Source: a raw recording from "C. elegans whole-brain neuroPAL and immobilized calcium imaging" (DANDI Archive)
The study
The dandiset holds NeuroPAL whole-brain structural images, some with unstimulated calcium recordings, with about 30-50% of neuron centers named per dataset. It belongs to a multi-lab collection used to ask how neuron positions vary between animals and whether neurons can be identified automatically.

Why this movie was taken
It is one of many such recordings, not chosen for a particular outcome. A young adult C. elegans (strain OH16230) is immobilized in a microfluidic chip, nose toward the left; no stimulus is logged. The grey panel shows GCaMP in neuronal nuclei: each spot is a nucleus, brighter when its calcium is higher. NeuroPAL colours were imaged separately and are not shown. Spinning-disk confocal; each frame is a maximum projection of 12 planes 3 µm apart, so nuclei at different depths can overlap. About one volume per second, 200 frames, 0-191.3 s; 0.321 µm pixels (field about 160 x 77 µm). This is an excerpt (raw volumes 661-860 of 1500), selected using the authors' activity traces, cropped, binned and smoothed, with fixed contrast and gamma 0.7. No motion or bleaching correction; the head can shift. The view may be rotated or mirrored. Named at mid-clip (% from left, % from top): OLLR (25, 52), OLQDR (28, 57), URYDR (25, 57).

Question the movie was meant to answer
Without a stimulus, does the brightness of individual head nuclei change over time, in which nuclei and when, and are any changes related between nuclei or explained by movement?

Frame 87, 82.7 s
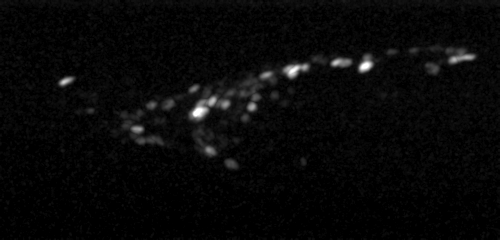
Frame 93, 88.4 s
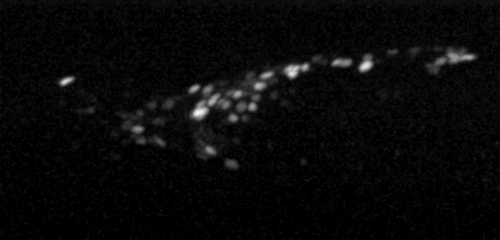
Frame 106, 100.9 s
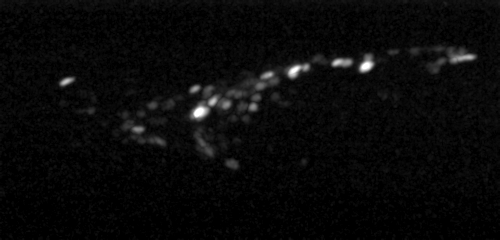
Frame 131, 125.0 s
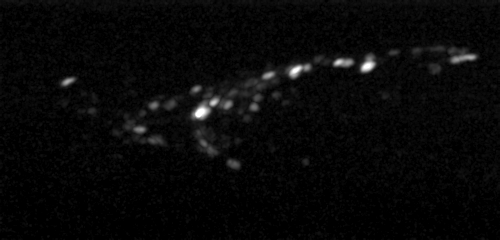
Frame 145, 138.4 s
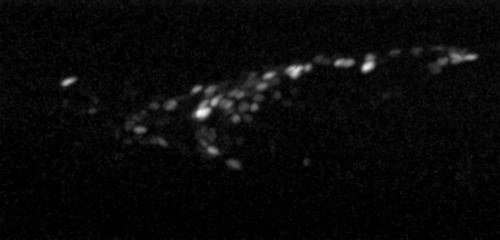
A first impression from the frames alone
A failed switch followed by a successful one: the aborted bout recruits the late-joining cells only weakly. Seen: the same lower ganglion neuron leads both recruitments. In the first (about 84-97 s) the second upper-front cell and the cell above the rear of the ganglia stay weak, and the trio recovers front member first. In the second (from about 136 s) those cells become bright by about 142-152 s and the state lasts to the end. Inference: commitment may need recruitment past a threshold as well as a weakened trio, as in a bistable network with mutual inhibition. The late cells could instead simply follow from the longer bout and play no part in stabilizing it.

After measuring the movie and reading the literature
A brain-state switch starts, fails, later succeeds
In an unstimulated, immobilized worm, a group of head neurons lights up for about ten seconds and collapses, then fifty seconds later lights up and stays on; at equal times after the start 11 of 17 cells were as bright in the failed attempt and 6 were dimmer, too few events to say whether those cells decide the outcome.

What cannot be decided comes first. Whether late-joining cells, or a weakened trio, make a switch hold needs many attempts and, for cause, perturbation. This excerpt holds one failed and one successful attempt.

What is seen: head neurons in this unstimulated worm alternate between two opposed groups. When a bright 'trio' weakens, a dense ganglion ensemble lights up. One nucleus has the earliest onset of the 15 measured in both attempts, at 83.4 and 135.7 s, though by less than one frame. The first attempt collapses after about 89 s; the second lasts to the end. The second upper-front cell reaches 48% of its later level in the failed attempt, and the cell above the rear 40% or 2%, depending on which was meant. The claim that the front trio cell recovers first is not resolved.

Weak late cells are expected of any attempt that ends early, so the test is brightness at equal time after the start. Eleven of 17 cells are not lower in the failed attempt and the median difference is -0.01. Six are lower, including both cells the first reader named. Late cells are lower in 4 of 10 cases and early cells in 2 of 7 (p 1.0); after removing three unreliable or untestable cells, 4 of 8 and 1 of 6 (p 0.30). A cell's lateness predicts its peak but not its deficit. Truncation thus explains much of the observation, not all of it.

The deficits are not simply optical: two of the three tested survive in pixels away from bright neighbours, and the third shrinks. Drift is slow, and saturated trio centres were avoided. But the deficits, mostly 0.09-0.19, are similar to the difference between two full bouts in another animal (median 0.12).

Two other animals give mixed evidence. In 16013643 the short bout is the weakest of three in 10 of 20 cells, which favours the threshold idea, yet one cell there is early in one full bout and absent at that time in the other. In 16013636 only 3 of 13 cells are lower. Trio level at onset differs here in 2 of 3 cells, but in 16013643 the opposed cells do not separate failure from success.

The source paper could not be opened; the record does not report this. The idea is in print: PMC7862714 describes failed forward switches in immobilized animals and predicts separate initiating and stabilizing neurons. What is left as new is a cell-by-cell count from a single failed bout. That the trio is reversal-command cells is inferred, not shown. The full 1500-volume recording with cell names is the next test.

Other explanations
1. Threshold/commitment: some cells must be recruited for the new state to hold. FOR: the 6 of 17 and 10 of 20 counts above; (251,75) and (294,62) keep their deficit in far-side pixels. AGAINST: early/late difference not significant (p 1.0; p 0.30 after exclusions); 16013636 does not show it (3 of 13); (399,189) in 16013643 is 0.83 at +5 s in one full bout and 0.03 in the other, so that cell's early recruitment is not required. About 25%.

2. The trio's prior weakening decides, late cells follow. FOR: 2 of 3 trio cells are 0.16-0.20 lower at the successful onset and were already declining. AGAINST: a shallower dip near 68 s (0.69-0.90) recruited no clear ensemble; in 16013643 the opposed cells do not separate outcomes: 7 of 8 are higher at one successful onset than at the failed one, and none at the other. About 15%.

3. Artefact: drift, saturation, bleaching, projection overlap. About 5% for the whole pattern. Spill matters for (208,89), whose deficit shrinks from -0.11 to -0.07 in far-side pixels; (294,62) is plainly visible only from about +6.5 s.

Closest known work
PMC7862714 (opened; Nonlinear Control in the Nematode C. elegans, 2021) is nearest. Same: 'reversal bouts' in immobilized animals that start in reversal, move to forward, fail and return; explained by a less stable fixed point in a two-state model; predicts that initiating neurons without stabilizing neurons would give a failed forward initialization. Differs: two PCA modes, no per-cell comparison at matched latency. Left as new: only the per-cell counts here, from one failed and one full bout in this animal.

PMC8570696 (opened; Sordillo and Bargmann 2021): RIM stabilizes mutually exclusive states; perturbation and behaviour, no failed-versus-full recruitment comparison in the passages read.

PMC13661047 (opened): AVA and RME anti-correlated with long time courses; passages read do not treat aborted switches.

PMC6624016 (not opened; abstract): population dynamics predict future motor commands.

Kato 2015 was not found; known here only as a data source cited in PMC7862714.

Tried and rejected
- Trio amplitude at spot centres: saturated; unsaturated surrounding pixels used.
- Leaky deconvolution: orderings depend on fitted decay times; not used.
- Alignment on four core cells: (251,75) and (208,89) deficits persist in raw traces with all four; the background-subtracted printout was cut off, so seen there for two alignments only. Fitting the alignment to six early cells moves it 0.1 s and changes little.
- First version of this report listed two or three lagging nuclei and a 'fixed order'; the full count is 6 of 17 and the fixed-order wording is withdrawn.
- It also named two weak cells in 16013643 and set aside medians at +5 s as post-collapse. At +2 to +3 s, before that collapse, the count is 10 of 20 and the medians are -0.14 and -0.05.
- (170,103) rises before the second onset and near 68 s without recruitment: dim, not pursued.

